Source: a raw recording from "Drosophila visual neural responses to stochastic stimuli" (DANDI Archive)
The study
The authors altered ion channel expression in single cell types of the fruit fly motion-detection circuit, and imaged neurons in the optic lobe of living flies viewing visual stimuli, to ask how the timing of excitatory and inhibitory inputs relates to the speed tuning of motion detection. Mi1 neurons are excitatory medulla inputs to the direction-selective T4 cells.

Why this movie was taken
It is one of many recordings made to measure response dynamics of individual cell types; others include control flies and flies with NaChBac in Mi1. This female fly overexpresses the potassium channel slowpoke in Mi1. One panel: two-photon fluorescence (930 nm) of Mi1 axons with GCaMP6f, brighter as calcium rises. The clip has 195 frames, 0 to 59.69 s, each averaging 4 raw frames (about 0.31 s per frame, using the stated 13 Hz; the series header says 3 Hz, taken to be an error). It is raw frames 363-1142 of 11576, so 0 s is not the recording start. Stimulus type and times in this clip are not stored; stripes or uniform flicker are probably stray light. Stored frames appear motion-corrected; 231 raw frames shifted over 8 px were moved back, leaving black margins and possible jumps. Smoothed by 1 px, fixed contrast, enlarged 2x; no bleaching correction; orientation and scale unknown.

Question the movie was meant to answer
How does calcium signal in these Mi1 axons vary over time and between places during the visual session, if at all?

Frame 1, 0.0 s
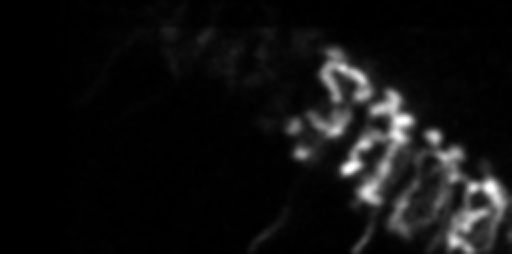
Mi1 neurons relay brightness increments through the fly's medulla, with one cell serving each retinotopic column. Other work shows that they receive lamina input (from L1 and L3, among others), respond largely with graded voltage changes, and release acetylcholine onto T4 dendrites in layer M10. There, Mi1 excitation combines with differently timed inputs, including inhibition, to make T4 direction selective. Slowpoke is a BK-type potassium channel opened by depolarization and calcium. Overexpressing it should speed repolarization and could shorten or shrink Mi1 responses, so the experiment asks how input timing shapes motion tuning. GCaMP6f reports the resulting calcium, smoothed by its own kinetics.

Here a row of Mi1 arbors, probably neighbouring columns, forms a curved band. Each has looping branches studded with swellings that are likely presynaptic boutons, while the thin neurites leaving the band are probably their connecting axon shafts. Boutons are brightest, adjoining branches intermediate, and one arbor within the band is clearly dimmer than its neighbours. The faint processes beyond the band may lie out of focus or express little indicator. Since brightness also depends on indicator amount and bouton volume, this single frame sets a starting pattern but cannot show which axons are active.

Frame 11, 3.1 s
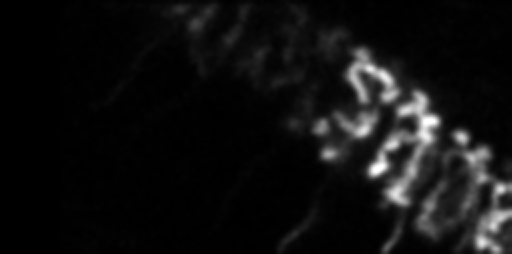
The outer Mi1 columns, faint at first, answer what was probably a light increment in the stimulus, with a large calcium peak and then a smaller sustained signal. Their arbors begin to brighten at 0.3 s, stand several-fold above rest at 0.6 to 0.9 s, hold at about half of that peak from 1.5 to 2.2 s and are faint again by about 2.8 to 3.1 s. A diffuse glow, probably stray stimulus light, steps up across the whole tissue at 0.3 s and drops away between 2.2 and 2.5 s, so calcium rises and falls with the light. The glow is far too weak to produce the arbors' rise, although it may account for most of the outermost shaft's.

In other work, Mi1 depolarizes when light increases and hyperpolarizes when it decreases (PMC6079023), and shared depolarization opening calcium channels in neighbouring columns fits this. The fall from peak to plateau probably reflects adaptation in the input or in Mi1 itself. The final drop would combine loss of drive, calcium clearance and GCaMP6f unbinding.

The bright arbors respond too, but weakly: the arch-shaped one gains about a fifth and the two boutons just outside it somewhat more. The outer arbors evidently contain ample indicator, so low expression no longer explains their faintness. The blur at 2.5 s and the later sideways jump are movement, not calcium.

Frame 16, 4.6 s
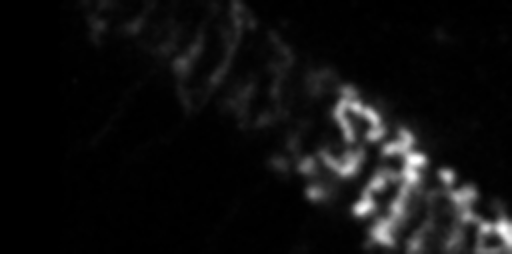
The Mi1 axons show no second clear calcium transient here, as would be expected if the earlier light does not return: the diffuse glow stays low, the outer arbors stay near their resting faintness, and their brighter neighbours keep nearly the same bouton-to-branch pattern. A small brightening in the column just outside the arch-shaped arbor at 3.7 s comes while the whole row is sliding, so it is hard to credit to calcium. The slight dips and softer outlines in the bright boutons at 3.4 and 4.0 s fit movement better than synchronized calcium loss.

At 4.3 s the whole row smears into overlapping copies, and by 4.6 s the same loops reappear sharp but displaced, with the bright group's shafts out of view. The brain was probably pushed by the fly's own movement, such as muscle contraction. This jolt did not make the outer arbors flare, which supports reading their earlier rise as a response to light rather than a product of motion.

The bright arbors' steadiness could mean sustained resting calcium, or simply more indicator or better focus. The quiet after the light cannot be credited to slowpoke, since any ON-sensitive Mi1 cell should fall silent then.

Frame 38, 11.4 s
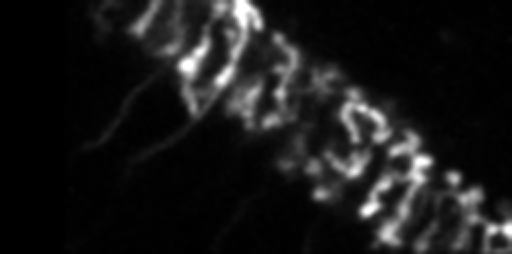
Neighbouring Mi1 columns raise their calcium at different times and then converge on a shared peak, as expected if each axon follows its own small patch of visual field while a common stimulus drives them all. A small rise in the columns nearest the arch-shaped arbor comes first, at 4.9 s, but the row is blurred then and it is largely gone by 5.8 s. The outermost arbor and its thin shaft brighten next, from 5.5 to 6.2 s, and are falling by 6.8 s just as the looped arbor's neighbour toward the bright group peaks. The looped arbor climbs in steps from about 6 s. Its neighbour drops sharply at 8.9 s while the looped arbor is high, then recovers. By 11.4 s all three are strong together.

The exchange at 8.9 s, with sharp outlines in the bright group, favours real calcium signals. Each rise includes shaft as well as branches where both are visible, so depolarization probably spreads through the axon and opens calcium channels along it. The looped arbor's long climb probably reflects continued input rather than indicator decay.

Slowpoke therefore does not abolish these signals, though any shrinking needs controls. The bright group changes little, its arch-shaped arbor gaining modestly near 10.5 s.

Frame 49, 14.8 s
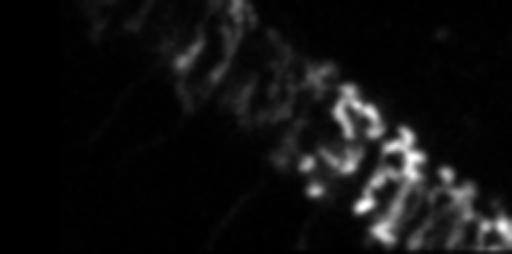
Calcium falls back in all the active Mi1 columns within about two seconds, so a drive common to them is probably ending, with only a short stagger between patches of visual field. The fall passes inward along the row: the outermost arbor and its shaft reach half at about 12.2 s, the looped arbor at 12.5 s, its neighbour toward the bright group at 12.7 s and the column just outside the arch-shaped arbor at 12.9 s. The neighbour is already faint by 13.5 s. The looped arbor nearly is by 13.8 s, then recovers a little at 14.2 s and fades again.

Brightness in these patches may be dropping in turn, or the responses may be adapting to light that persists. The full declines last over a second, slower than GCaMP6f decay alone should be, so input or calcium clearance probably sets their pace. Added slowpoke current could hasten repolarization, but cannot by itself explain the stagger.

The steady group brightens modestly by 14.8 s, most clearly in its arch-shaped arbor and the two boutons beside it. Its outlines also sharpen and shift, so a focus change could contribute.

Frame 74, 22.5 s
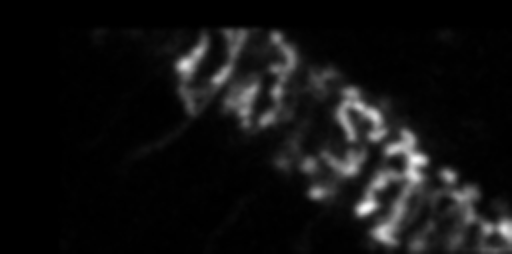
The outer Mi1 columns rest for several seconds and then begin another round of calcium signals, probably because excitatory drive is weak until about 20 s. From 15 to 19 s they stay near their low level, apart from a brief rise of the outermost arbor and shaft at 16.3 s, and all are low at 18.5 s. The looped and outermost arbors lift slightly at 19.7 to 20.0 s and the outermost then fades again. The looped arbor's shaft emerges by 20.9 to 21.2 s and its neighbour toward the bright group rises from 21.5 s. Both are bright along their branches at 22.5 s, while the outermost stays faint.

The two main risers start within about half a second of each other, so a common change in light could drive both, with local differences deciding which column leads and why the outermost stays out. The repetition suggests that these slowpoke-expressing axons still recover and respond again.

The bright group's dip at 21.2 s is probably not inhibition: whole connecting branches drop out while one large bouton stays bright, as in a brief focus shift. By 22.5 s its pattern is restored, so refocusing alone poorly explains the outer arbors' brightening.

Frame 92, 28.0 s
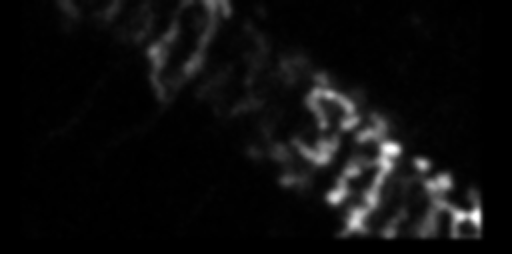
The outer Mi1 columns share a sustained calcium signal and then lose it in sequence, so drive probably lasts longest toward the outer end of the row. The looped arbor stays high from about 22.8 to 26.8 s, too long for GCaMP6f decay, so its excitation must have continued. The outermost shaft and branches join later, building from about 23.7 s to a peak near 26.2 s.

The inner side lets go first. The looped arbor's neighbour dims from about 25 s and is nearly faint by 27.1 s, along with the column just outside the arch-shaped arbor. The looped arbor begins to fall only after 26.5 s and the outermost follows it closely. Their half-falls come about a second after the inner pair's, which fits excitation ending in one visual patch before the next.

The looped arbor is already dimming along branches and shaft at 27.4 s, before the row smears and jumps at 27.7 s. Its further drop at 28.0 s should be read with care, because the arch-shaped arbor also loses some signal across the jump while the largest bouton does not. Drive may have stopped abruptly, but movement probably exaggerates the speed. Slowpoke clearly permits sustained calcium here.

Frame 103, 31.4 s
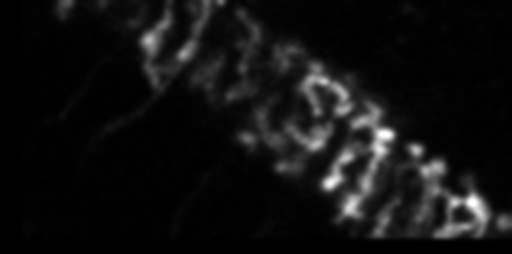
The looped Mi1 column reaches baseline, fires one brief calcium pulse of its own and nearly returns to baseline before several columns rise together, so local and shared drive both act here. Its branches are faint from 28.9 to 29.5 s. At 29.8 s branches, boutons and shaft brighten together, more than doubling within 0.3 s, then fade over about a second and are faint again at 31.1 s. The neighbour toward the bright group stays faint throughout, so this pulse probably reflects input to a single visual patch. Depolarization probably spread along the whole axon, opening calcium channels in branches and shaft alike.

At 31.4 s the looped arbor rises again, this time with its neighbour and the column just outside the arch-shaped arbor, while the outermost shaft becomes easier to see. The arch brightens in the same step. Such a common onset suggests a change in light over several patches at once.

The softening of every arbor at 28.6 s fits movement, not shared calcium loss. The two rises less than two seconds apart show that slowpoke-expressing axons can respond again soon after decay, but whether the channel speeds this recovery needs controls.

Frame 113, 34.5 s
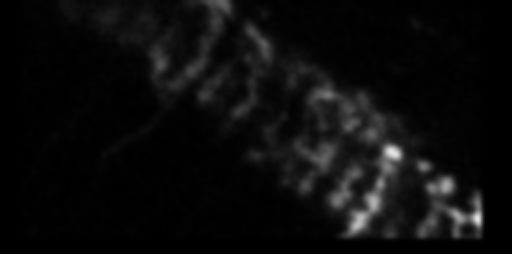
The Mi1 columns complete a nearly synchronous calcium rise and then relax at different rates, so a change in light common to these patches probably starts the response and local input shapes its end. By 31.7 s the looped arbor has risen about fourfold from 31.1 s, and its neighbour toward the bright group and the outermost column have risen with it. The column just outside the arch-shaped arbor peaks then too. The arch also gains about half while staying sharp, whereas the largest bouton hardly changes. The bright end of the row therefore includes columns that answer the same event.

The column outside the arch falls first, back to low level by 32.3 to 32.9 s, and the neighbour dims over the following second. The looped arbor declines more slowly and the outermost shaft lingers to 32.9 s. These unequal declines suggest tapering drive or calcium clearance rather than GCaMP6f unbinding alone.

The later dimming is not a reliable calcium signal. Every arbor softens at 33.8 s, and by 34.5 s the tissue is displaced, with the arch largely lost while one large bouton stays bright. Brain movement in depth probably changed which branches are in focus, so it remains unclear whether the outer columns returned to baseline.

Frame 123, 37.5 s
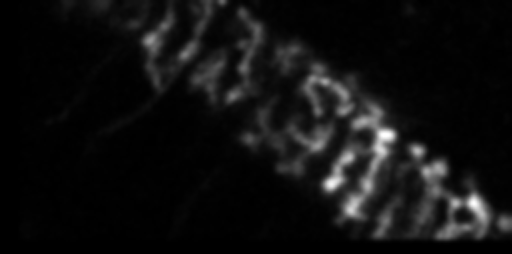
The outer Mi1 columns let their calcium fall at different times, then recover together almost at once. The looped arbor brightens briefly at 35.4 s, along its shaft as well, while its neighbour toward the bright group is low. The column just outside the arch-shaped arbor brightens at 35.7 s and fades by 36.6 s. Both come while the row is displaced and partly out of focus, but the signals peak in different columns at different moments, so local input probably contributes. The neighbour reaches baseline by about 36.3 s and the looped arbor, with its shaft nearly lost, by 36.9 to 37.2 s, when the outermost shaft is faintly visible.

At 37.5 s the looped arbor, its shaft, the neighbour and the column outside the arch all roughly double or more within 0.3 s. The bright group is sharp and almost unchanged from 36.6 to 37.5 s, so refocusing cannot easily explain this; shared or near-simultaneous depolarization is likelier. The outer columns therefore did approach baseline, which was unclear before.

In the bright group, the arch and connecting branches reappear by 36.6 s along with a tissue shift, supporting focus loss rather than calcium loss at 34.5 s. A smaller real calcium rise there cannot be excluded.

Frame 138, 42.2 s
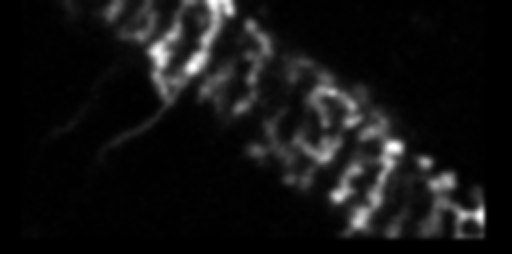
The outer Mi1 columns build together to their strongest calcium peaks so far, while smaller, separate inputs ride on this shared climb. The neighbour toward the bright group and the column beyond it dip partway back toward rest at 38.2 s while the looped arbor holds, and both recover by about 38.8 s. The looped arbor and its shaft then climb to a maximum at 40.6 s, the column outside the arch-shaped arbor peaks at about 40.9 s and the neighbour at 41.2 s. The outermost column follows a more broken course: clear at 39.1 s, weak at 40.0 s, and strongest at 41.5 to 41.8 s.

The arch takes part as well. It gains nearly half between 38.2 and 40.9 s with its outline intact, while the largest bouton beside it changes by less than a tenth. Focus cannot readily explain so uneven a rise, so the arch's axon is probably depolarized too, with a smaller fractional change because its resting signal is high.

Stepwise climbs fit graded depolarization, with new excitation probably arriving before calcium from the last has cleared. By 42.2 s the neighbour has dropped by half while the looped arbor stays bright; the tissue shifts from 41.8 s and may exaggerate that fall. Such large, repeated signals again show that slowpoke leaves these axons responsive.

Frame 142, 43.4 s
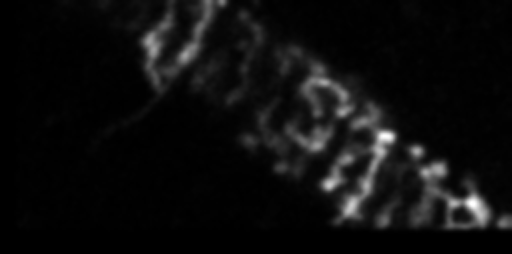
The outer Mi1 columns all lose calcium now, the common end of their large shared response, so excitatory drive is probably waning across several neighbouring visual patches. The neighbour toward the bright group, which started falling first, dims steadily and is faint by 43.4 s. The outermost column's shaft fades to near invisibility over the same time. The looped arbor falls last, losing about half of its signal along branches and shaft but keeping clear residual calcium, perhaps because it began higher or still receives some input.

The doubled outlines in every arbor at 43.1 s are movement. By 43.4 s the bright group is sharp again and its largest bouton is almost as bright as at 42.2 s, so focus loss cannot easily explain the outer decline. The arch-shaped arbor ends somewhat dimmer, as if it shares weakly in the same loss of drive. The neighbour's continued dimming also suggests that its fall at 42.2 s was at least partly real.

Calcium clearance and GCaMP6f unbinding probably both shape this fall of about a second. Slowpoke current could hasten the repolarization beneath it, but this clip alone cannot show that.

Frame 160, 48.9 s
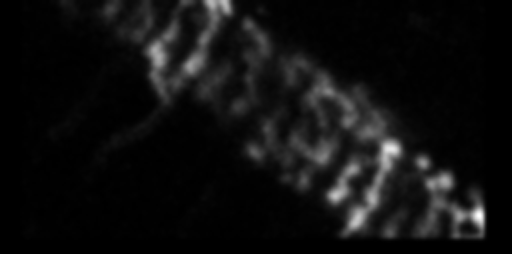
The outer Mi1 columns pass through a quiet spell and then signal one at a time, so weak local inputs probably act here without the shared drive of the last peak. The looped arbor finishes losing signal by 44.3 s and stays low through 47.1 s, apart from a faint lift at 46.5 s. During that time its neighbour toward the bright group lights up along its branches at 45.2 s, to roughly a third of its last peak, stays slightly raised and fades by 47.1 s. The column just outside the arch-shaped arbor then fires a strong brief signal, peaking at 47.4 to 47.7 s, and falls as the looped arbor and its shaft return by 48.0 s with the neighbour still faint.

Excitation therefore probably reached these visual patches at different times, opening calcium channels in one axon while adjacent axons repolarized. Drifting light alone would not readily give this order, which jumps back to the looped column. The bright group changes little through 48.0 s, so focus cannot explain the exchange.

The tissue shifts from 48.6 s and the arch blurs by 48.9 s, while the looped arbor stays bright. The outermost branches emerge with only a weak shaft signal, so movement into view may contribute.

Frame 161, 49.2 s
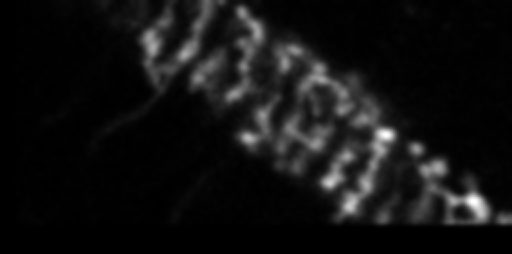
The Mi1 columns between the looped arbor and the arch-shaped arbor switch on sharply, probably because excitation reaches several visual patches at nearly the same time. The looped arbor's neighbour and the column just outside the arch both roughly double within 0.3 s, along their branches and boutons. The neighbour is now about three times as bright as at 48.3 s, before the jolt, when the row lay in nearly the same place. That makes a real calcium rise much likelier than simple return to focus.

The row does settle back as it shifts, and the arch sharpens and regains some signal, so refocusing may add to the change nearest the arch. The bright group's largest bouton barely alters.

The looped arbor does not share the jump. Its branches stay strong and its shaft narrows to a crisp line, so its depolarization probably still continues. The outermost branches fade just as the row returns, which supports the suggestion that movement, more than calcium entry, brought them into view at 48.9 s.

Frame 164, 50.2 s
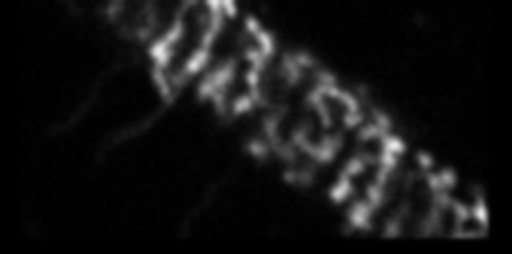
Excitation now strengthens toward the outer Mi1 columns while it slackens briefly nearer the bright group. The looped arbor and its neighbour each gain nearly half again in brightness between 49.2 and 50.2 s, along branches and, for the looped arbor, its shaft. The outermost shaft is already emerging at 49.8 s, before the tissue shifts at 50.2 s, suggesting a real calcium rise there as well, although the shift may exaggerate its clarity and that of nearby branches.

The column just outside the arch-shaped arbor behaves differently. Its end bouton and adjoining branch lose about a third of their signal from 49.2 to 49.8 s, then partly recover. The arch and the bright group's largest bouton keep nearly the same brightness over that time, so focus loss is an unlikely cause. A fall this quick could follow GCaMP6f decay after drive stops abruptly, and the recovery suggests only a short pause.

Neighbouring axons therefore move in opposite directions for about half a second, even as most of the row climbs, which fits separate visual inputs superimposed on a common drive.

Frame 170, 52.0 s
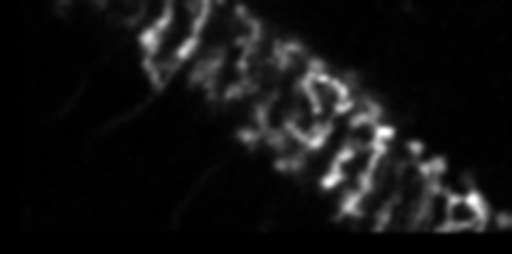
The outer Mi1 columns reach another shared calcium peak and then lose signal over overlapping times, so excitatory drive is probably waning across several visual patches but ending soonest at the outermost one. The outermost shaft and branches flare at 50.5 and 50.8 s, are still clear at 51.1 s, fall to about half by 51.4 s and are faint by 52.0 s. This supports a real calcium rise beginning at 49.8 s, and the row is sharp for much of the fall, so the loss is not just blur.

The looped arbor's neighbour toward the bright group peaks at 50.5 s and is half gone by about 51.9 s, as if its input tapers or its calcium clears more slowly. The looped arbor peaks at 50.5 to 50.8 s, weakens along its shaft, but keeps clear branches at 52.0 s. The column just outside the arch-shaped arbor still holds then, so the decline moves inward along the row.

The arch is brighter here than at 49 s and stays so to 52.0 s, which may be its own slower response or the sharper focus from 50.5 s. Because the bright group remains sharp at 52.0 s, focus loss cannot easily explain the outer falls, although refocusing may exaggerate the peak.

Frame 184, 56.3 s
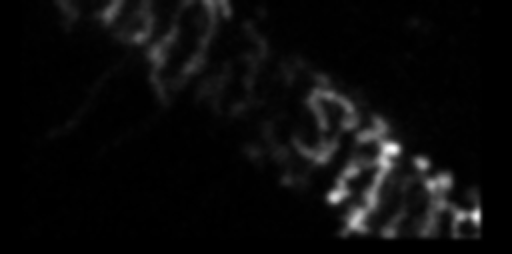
The Mi1 columns let calcium run down at different rates, and the decline now reaches the edge of the bright group, so excitatory drive probably ends first in the outer patches and last near the arch-shaped arbor. The looped arbor's neighbour is faint by about 52.9 s and the column just outside the arch by 53.5 s. The looped arbor falls, pauses near 53 to 54 s, then fades further, its shaft nearly lost by 54.8 s and its boutons much weaker by 55.7 s. GCaMP6f unbinding alone should be faster, so waning input or slow calcium clearance probably sets this pace.

The two boutons just outside the arch reappear strongly at 53.2 to 53.5 s as the row shifts, so that recovery is probably focus. From there to 55.7 s they lose over half of their signal and the arch about a third, with outlines still sharp. The largest boutons hold over that time, which argues against bleaching or general focus loss and suggests real calcium loss, though a local change in depth is possible.

The outermost shaft shows weakly at 53.5 s, fades by 54.8 s and is clear again by 56.3 s with its branches, as if that patch were re-excited while the looped arbor stays low. The tissue moves at 56.0 to 56.3 s, so movement may contribute, and probably deepens the arch's dimming then.

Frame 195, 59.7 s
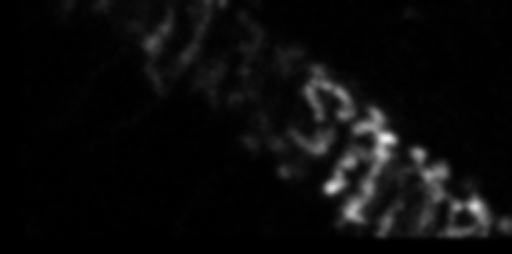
The outermost Mi1 column ends its latest calcium signal, and a brief rise follows in the columns farther in, so excitatory drive is now weak and local. The outermost branches and shaft are clear at 56.9 s, weaken by 57.8 s and are nearly gone at 59.7 s. The looped arbor stays low until 58.2 s. It then brightens with its neighbour toward the bright group at 58.5 to 58.8 s and fades by 59.4 s. Movement smears the row at 58.5 and 59.1 s, but at 58.8 s the outlines are sharp and both arbors are still raised, so some calcium probably entered.

By 59.7 s the bright group is sharp and its largest bouton is close to its brightness at 56.3 s, so lasting focus loss is unlikely to explain the faint outer columns. The arch-shaped arbor partly recovers as the row shifts, supporting movement as one cause of its earlier dimming.

Over the minute, the outer columns mostly rise and fall together in waves, with sub-second lags and occasional independent pulses, probably a shared stimulus filtered through local visual fields. The arch follows weakly, while the largest boutons stay nearly steady apart from a slow decline. Slowpoke permits these signals, but its effect on their size or speed needs controls and stimulus timing.

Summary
Mi1 axons relay brightness increments to T4 dendrites, one Mi1 cell per retinotopic column. Depolarization opens calcium channels, and GCaMP6f reports the calcium that enters.

A diffuse glow, probably stray stimulus light, came on at 0.3 s and ended between 2.2 and 2.5 s. The outer columns flared with it, peaking at 0.6 to 0.9 s, holding about half of that while the glow lasted, then falling to rest. Later they rose and fell mostly together, with strong signals around 11.4, 23 to 26, 32, 41 and 50.5 s and quiet spells between. Individual columns led or lagged, usually by under a second or so, and some fired alone: the looped arbor pulsed at 29.8 s, its neighbour rose at 45.2 s and the column outside the arch at 47.4 s.

The arch-shaped arbor at the edge of the bright group shared several of these waves weakly. The largest boutons changed little, apart from brain movements and a slow decline. Slowpoke did not abolish calcium signals, but whether it shortened or shrank them cannot be judged without matched controls.

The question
The movie answers this in large part. Calcium clearly varies in time and between places. The outer columns commonly change four- to fivefold, the arch nearly twofold and the largest bouton by about a fifth. After the first seconds the looped arbor and its neighbour are strongly correlated (about 0.87), yet they can separate, as at 8.9, 29.8 and 45 to 48 s. The correlation survives removal of the bright group's own fluctuations, so focus does not explain it.

The first response probably followed light. What drove the later waves is not recorded. They recur roughly every 9 to 12 s, and two other slowpoke flies in the dataset show waves repeating about every 10 s, so repeated stimulus epochs are likely. Movements, as at 27.7, 34.5, 48.9 and 56.3 s, make individual changes there unreliable.

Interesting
1. Strongly and weakly varying columns adjoin. The bright group may receive steadier light, hold higher resting calcium, sit near indicator saturation or contain more indicator. I am confident of the contrast but unsure of its cause. Receptive-field mapping and a calcium-insensitive second fluorophore could separate these.

2. Shaft and branch signals rise together, clearly in the looped arbor at 29.8 s. Depolarization may open calcium channels along the whole axon, rather than only at release sites. I am fairly sure of the joint rise, less so of the mechanism. Faster imaging with a voltage indicator, and calcium-channel knockdown, would test it.

3. The first response has a peak, a plateau and a fast fall when the glow ends, while later signals are long and uneven. Adaptation in the inputs, in Mi1 or through added slowpoke current could shape the peak. I am fairly confident of the time course, but it is a single event. Repeated flashes of known timing in slowpoke and control flies would separate these causes.

